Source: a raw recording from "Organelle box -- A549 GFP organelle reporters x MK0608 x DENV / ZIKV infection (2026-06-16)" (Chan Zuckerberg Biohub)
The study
Live A549 human lung adenocarcinoma cells, each well carrying one GFP organelle marker and one mCherry virus reporter, are imaged with or without dengue or Zika virus, and with the replication inhibitor MK-0608 or its solvent DMSO.

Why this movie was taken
It is one of nine fields of the uninfected, DMSO (vehicle) control, for comparison with infected and drug-treated wells; it was not chosen for any event. Top left: GFP-G3BP1, a stress granule marker (maximum projection, perhaps not spanning the whole cell depth). Top right: label-free phase, one plane. Bottom left: mCherry reporter pAL40, a dengue infection sensor; from general knowledge, such sensors are anchored in the endoplasmic reticulum and move to the nucleus when cut by viral protease. Bottom right: merge, GFP green, mCherry magenta. Spinning-disk confocal, 0.353 µm per pixel in the full-size file. Only four frames, at 0, 6, 12 and 18 h after the first; cells can move, divide or detach unseen between them. Contrast is fixed, gamma 0.7; the brightest parts can saturate. No correction for bleaching, drift or focus.

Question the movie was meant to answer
Without virus or drug, how are G3BP1 and the sensor distributed in the cells, and do their distribution, brightness or the cells themselves change over 18 h?

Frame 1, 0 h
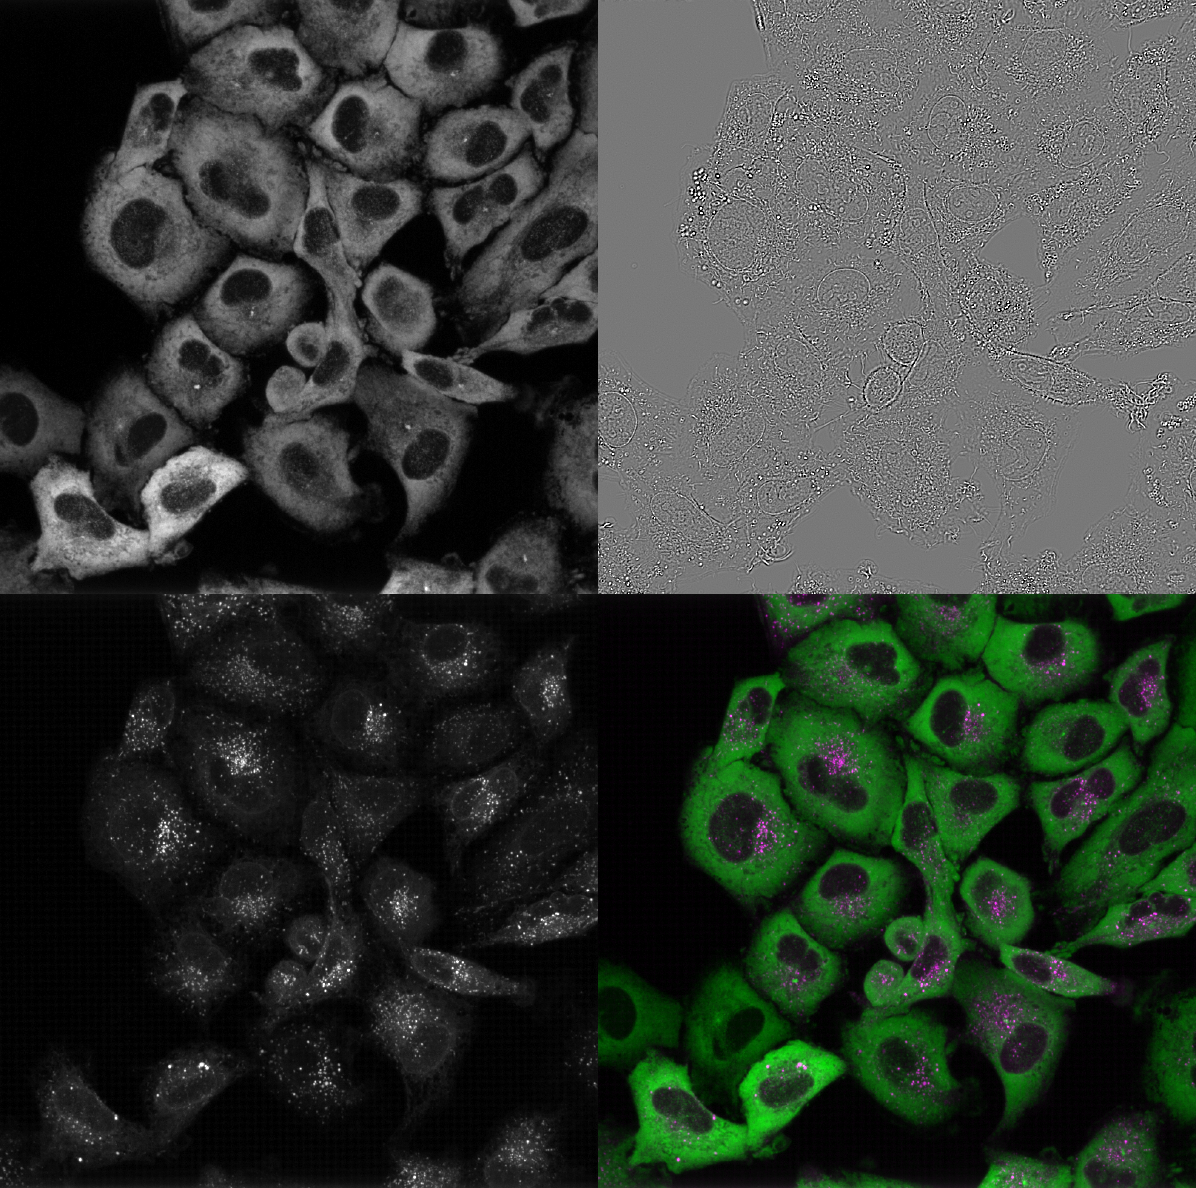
These A549 cells are at rest with respect to both pathways the experiment watches: there is no stress-granule response, and no sign of viral protease cutting the sensor. G3BP1 is an RNA-binding protein that normally stays dispersed in the cytoplasm. When translation initiation stalls, exposed mRNA drives it to condense into stress granules, a response that flaviviruses are known to limit (PMC6613768). Here GFP-G3BP1 fills the cytoplasm and is largely excluded from nuclei. Several cells hold one or two small bright spots beside the nucleus, too few to suggest a stress response; their identity is unclear. Two neighbouring cells are much brighter, probably from higher expression.

The dengue sensor does not accumulate in nuclei, as expected if it is uncut. A faint haze over nuclei is about as bright as the cytoplasm between puncta, and a thin rim outlines several of them, which fits sensor in the ER and nuclear envelope, including membrane above or below the nucleus. Most of the bright signal sits in puncta clustered beside the nucleus. These are possibly lysosomes, where mCherry keeps fluorescing (PMC3931630), so puncta alone should not be read as infection.

Most cells are spread and adherent, in a patchy layer with open space, and several nuclei are lobed or double. Two small rounded bodies near the centre could be newly divided, loosely attached or dying cells. The next 18 h test whether this baseline holds in vehicle alone.

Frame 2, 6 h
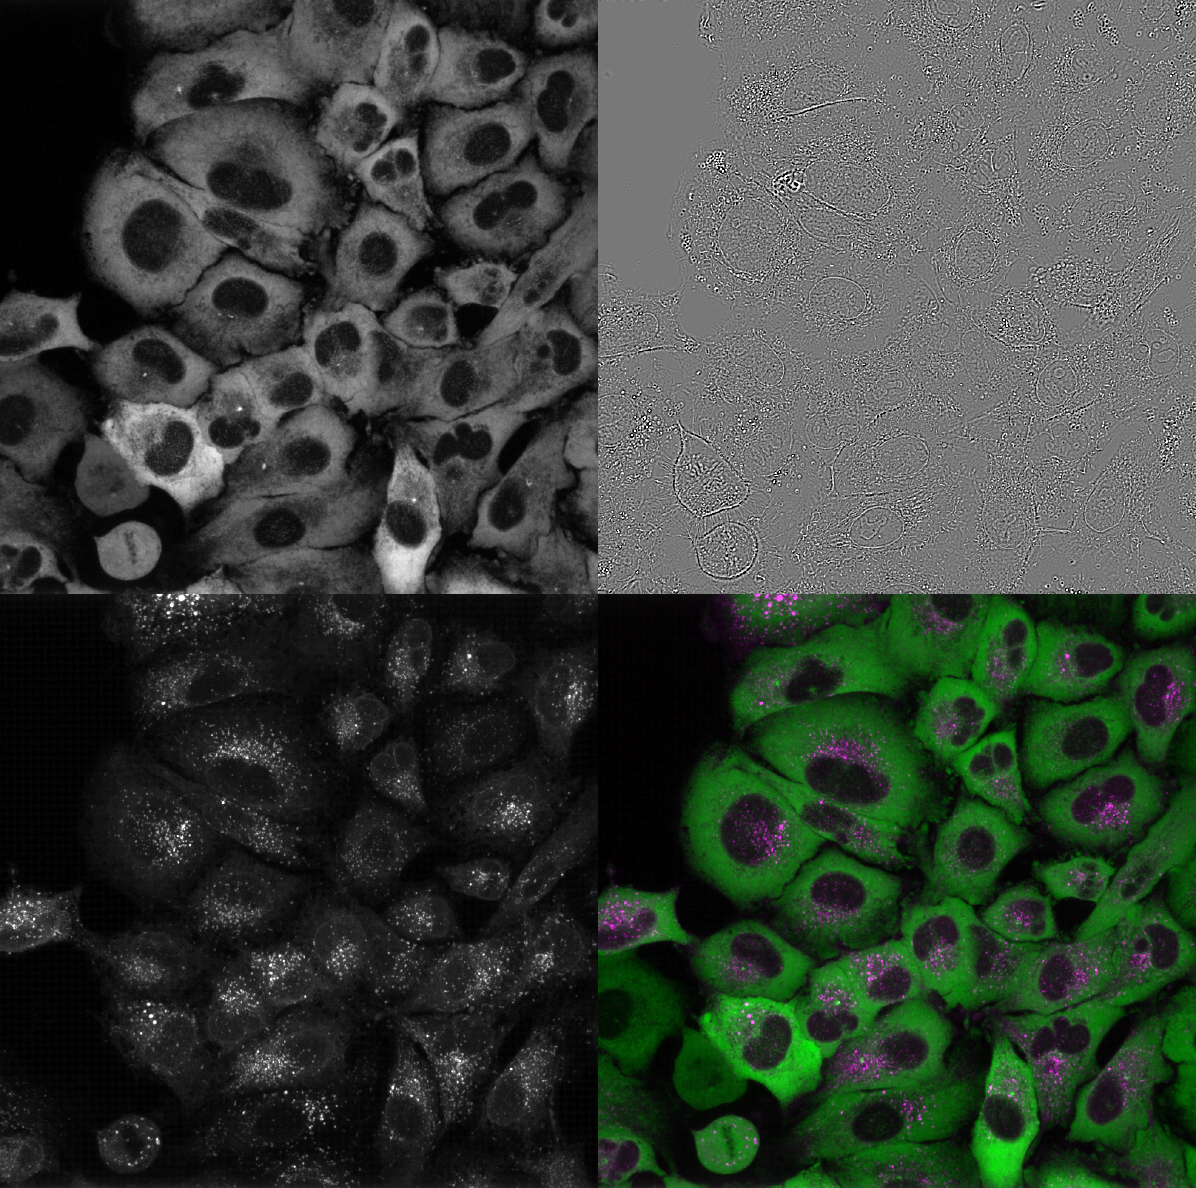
The cells keep growing and moving without triggering either pathway. One rounded cell is in metaphase: its condensed chromosomes exclude GFP-G3BP1 and form a dark bar across the cell, seen edge-on. G3BP1 stays diffuse around the plate, and sensor puncta are scattered around it rather than clustered beside a nucleus. With no nuclear envelope, this cell's sensor distribution says nothing about cleavage. Its dimmer, teardrop-shaped neighbour has lost a clear nuclear outline and shows almost no sensor; it may be entering mitosis or detaching.

Cells now occupy much of the open space, covering about 82% of the field against 67% at the start, and a slender cell lies wedged between two large ones that stayed in place. Migration and division probably both contribute, but six-hour gaps hide the paths. The two small central bodies can no longer be identified, so their fate is unresolved.

Interphase nuclei still do not concentrate the sensor: their faint haze stays close to the level of the surrounding ER-like signal. G3BP1 still forms only isolated juxtanuclear spots. In vehicle there is therefore no visible stress-granule response or sensor activation.

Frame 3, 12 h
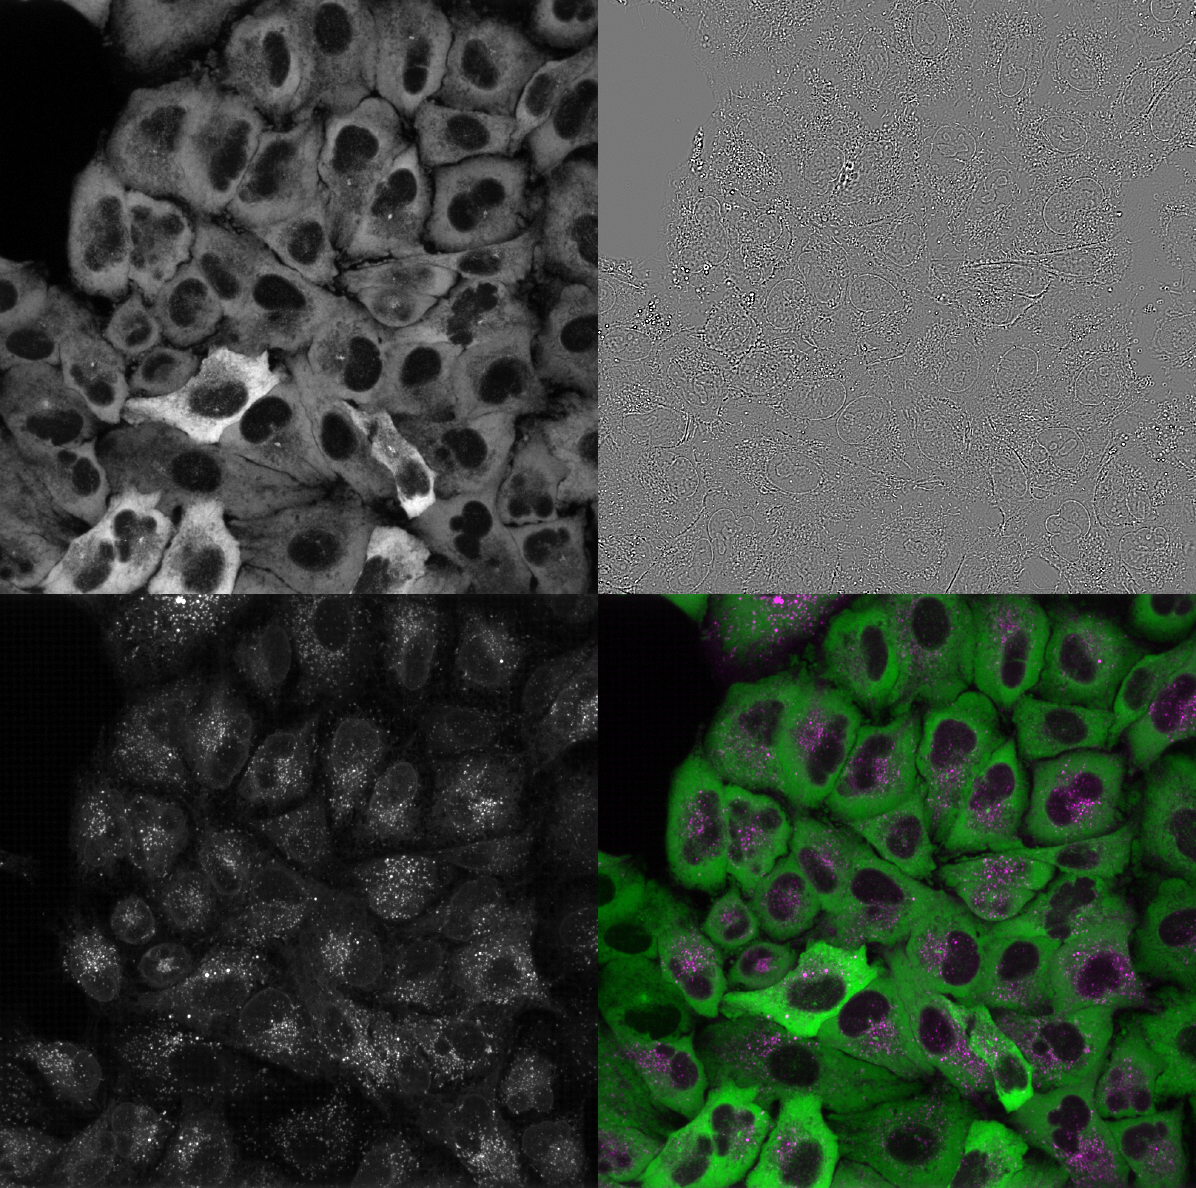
The layer is still turning over and filling in at 12 h, again without a stress-granule response. The two giant cells and the slender one between them can no longer be identified, and two side-by-side pairs of smaller cells now occupy that margin. Division of the giants is a tempting explanation, but migration could produce the same pattern. The metaphase cell and its teardrop neighbour are gone as rounded forms. Two small cells beside a G3BP1-bright cell could be recent daughters, though their parent is unknown.

Several cells have multilobed nuclei, one strikingly ragged, perhaps from faulty mitoses, which are common in aneuploid cancer cells. Such nuclei were already present at the start, so DMSO need not be the cause.

More G3BP1-bright cells are in view, mostly at one edge, while the typical cell is no brighter than at 6 h, so immigration or division of high expressers is likelier than a general rise. Their G3BP1 remains diffuse. The sensor shows no general dimming: a typical punctum is as bright as at 6 h, and average signal over cell area is slightly higher. Only the brightest puncta are weaker, possibly because a few strongly loaded cells left the field or shared their puncta at division, or from bleaching or focus. No nucleus fills strongly with sensor.

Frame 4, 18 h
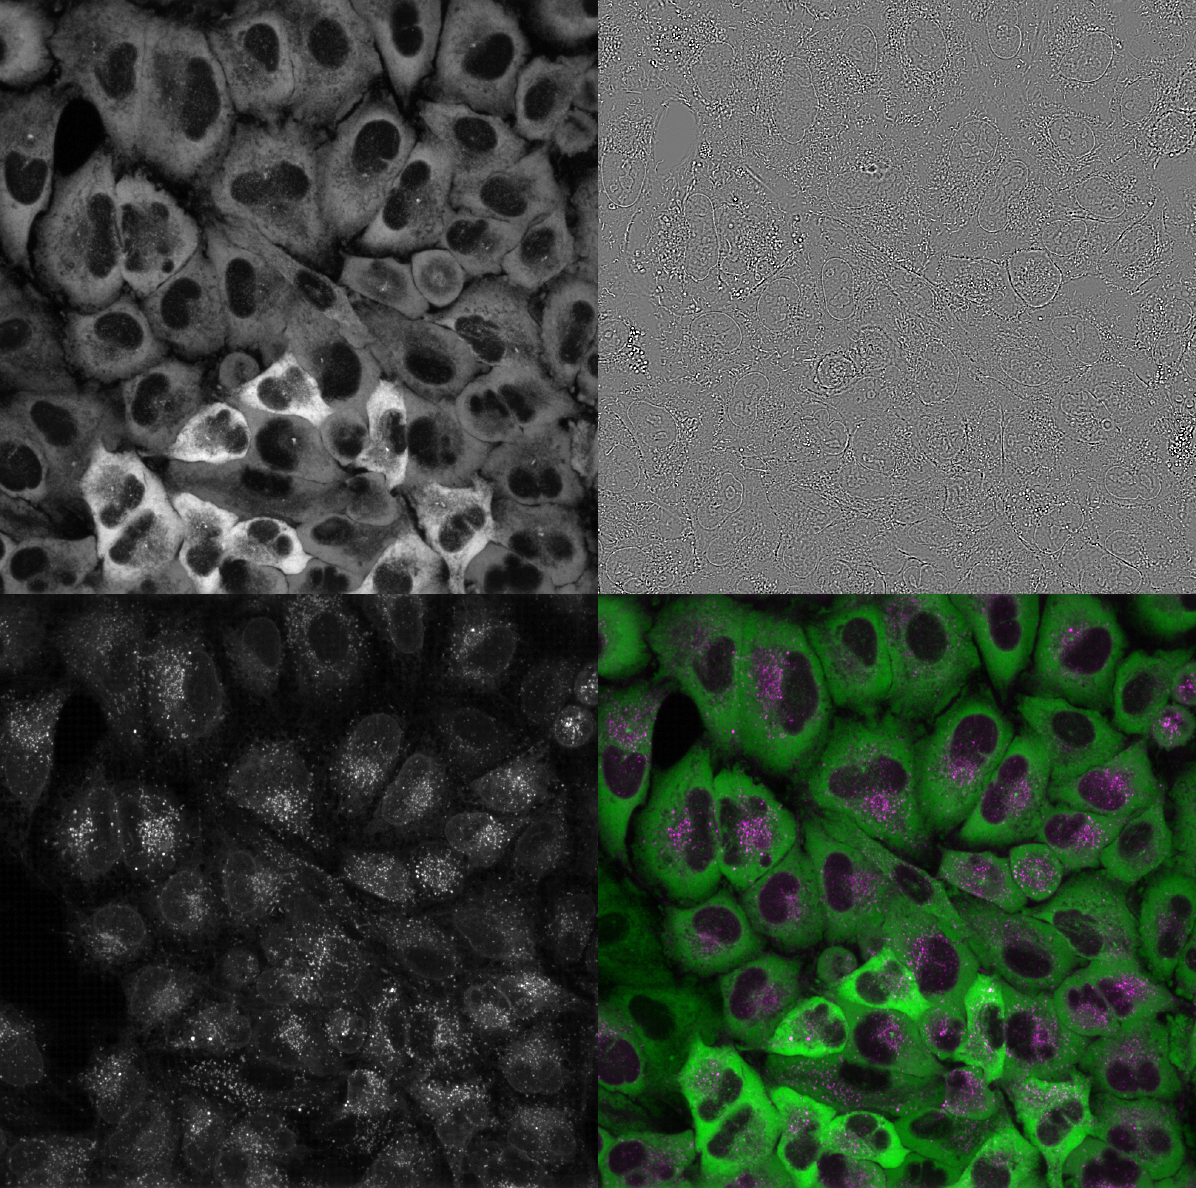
The cells keep spreading and probably dividing, and G3BP1-bright cells now serve as accidental lineage markers. Two of these cells sit where a single bright one lay at 12 h, and a second pair at the edge likewise replaces one bright cell. If high expression is inherited, division is now the likelier source of their rise in number, though no split was caught and some may have crawled in. One rounded cell may be in mitosis viewed end-on: its G3BP1 is dimmed in a ring around a brighter centre, as a chromosome rosette would do. But sensor puncta lie across the whole cell, including the ring, and its flatter neighbour has a similarly blurred nucleus with a bright centre, as did a pair at this site at 12 h. A thick, domed interphase cell is therefore about as likely.

Cells have closed most of the open area, now covering about 95% of the field and leaving a small oval gap. The cell with the fragmented nucleus and its neighbour remain attached and well spread, so that defect is not promptly lethal.

G3BP1 stays diffuse apart from isolated spots. The sensor still rims several nuclei, fitting ER and nuclear envelope, without strongly filling any. A few cells at one edge show almost no sensor and could not report infection. At the four times sampled over 18 h, neither readout is triggered in vehicle.

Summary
G3BP1 and the dengue sensor report two separate events. G3BP1 condenses into stress granules when translation initiation stalls, and the sensor should enter nuclei when viral protease cuts it. In these uninfected, vehicle-treated cells neither happens at 0, 6, 12 or 18 h. G3BP1 stays dispersed in the cytoplasm with isolated spots, while the sensor stays mostly in puncta near nuclei over a faint ER-like background. Two dengue-infected fields of the same experiment show both readouts can respond: most nuclei fill with sensor by 12 h, and some cells gather many G3BP1 condensates by 12 to 18 h.

The cell layer itself changes. Cells cover about 67% of the field at 0 h and 82%, 89% and 95% at the later times, and visible nuclei roughly double, from about 30 to 60. One cell is in metaphase at 6 h. By 12 h smaller cells stand where two giants had been; a rounded cell at 18 h is only possibly mitotic. Division and migration probably both fill the field, but the gaps hide their shares. G3BP1-bright cells become more numerous, mainly after 6 h, most simply by inheritance of high expression. Two small rounded bodies at 0 h were never traced.

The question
The movie answers this partly. Distribution is clear: all four frames show diffuse cytoplasmic G3BP1, largely excluded from interphase nuclei, and perinuclear sensor puncta. Nuclear sensor stays close to the level of the cytoplasm between puncta throughout; in infected fields it reaches roughly tenfold or more by 12 to 18 h. Neither pattern changes into a stress or infection response at the times sampled; a granule episode lasting an hour or two could be missed.

Brightness is less settled. More G3BP1-bright cells appear at 12 and 18 h, but the typical cell does not brighten. Sensor signal averaged over cell area rises by about a third, as it also does in another field of this well, and a typical punctum holds its brightness while the brightest weaken. Crowding into thicker cells could contribute to the rise, and bleaching or focus prevent firm conclusions. The cells do become more crowded, with mitosis clear at 6 h. Without an untreated well, the movie cannot isolate any DMSO effect.

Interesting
1. Sensor puncta dominate in uninfected cells, and nuclei carry a faint haze from 0 h onward, so the haze is not a late change. In infected fields the ER-like background fades as nuclei fill, yet puncta persist, suggesting a pool the protease does not empty. Puncta could be lysosomes, where mCherry keeps fluorescing (PMC3931630); the haze could be overlying ER, out-of-focus light or slight basal cleavage. LysoTracker, single z-planes, a cleavage-site mutant and a blot would separate these.

2. Reporter expression is patchy. G3BP1-bright cells cluster by 18 h, while some cells nearly lack sensor from the start. Clonal inheritance or sensor silencing could explain this; the heterogeneity is clear, its cause moderately likely to be heritable. Ten-minute imaging with lineage tracking, or sorting and regrowing each class, would test it. Sensor-poor cells could be miscounted as uninfected.

3. Cells tolerate lobed or fragmented nuclei: one such cell remains spread at 12 and 18 h. Faulty mitosis is plausible, but untested; lamina defects are an alternative. Histone and lamin labels, followed through division, with and without DMSO, would distinguish them.

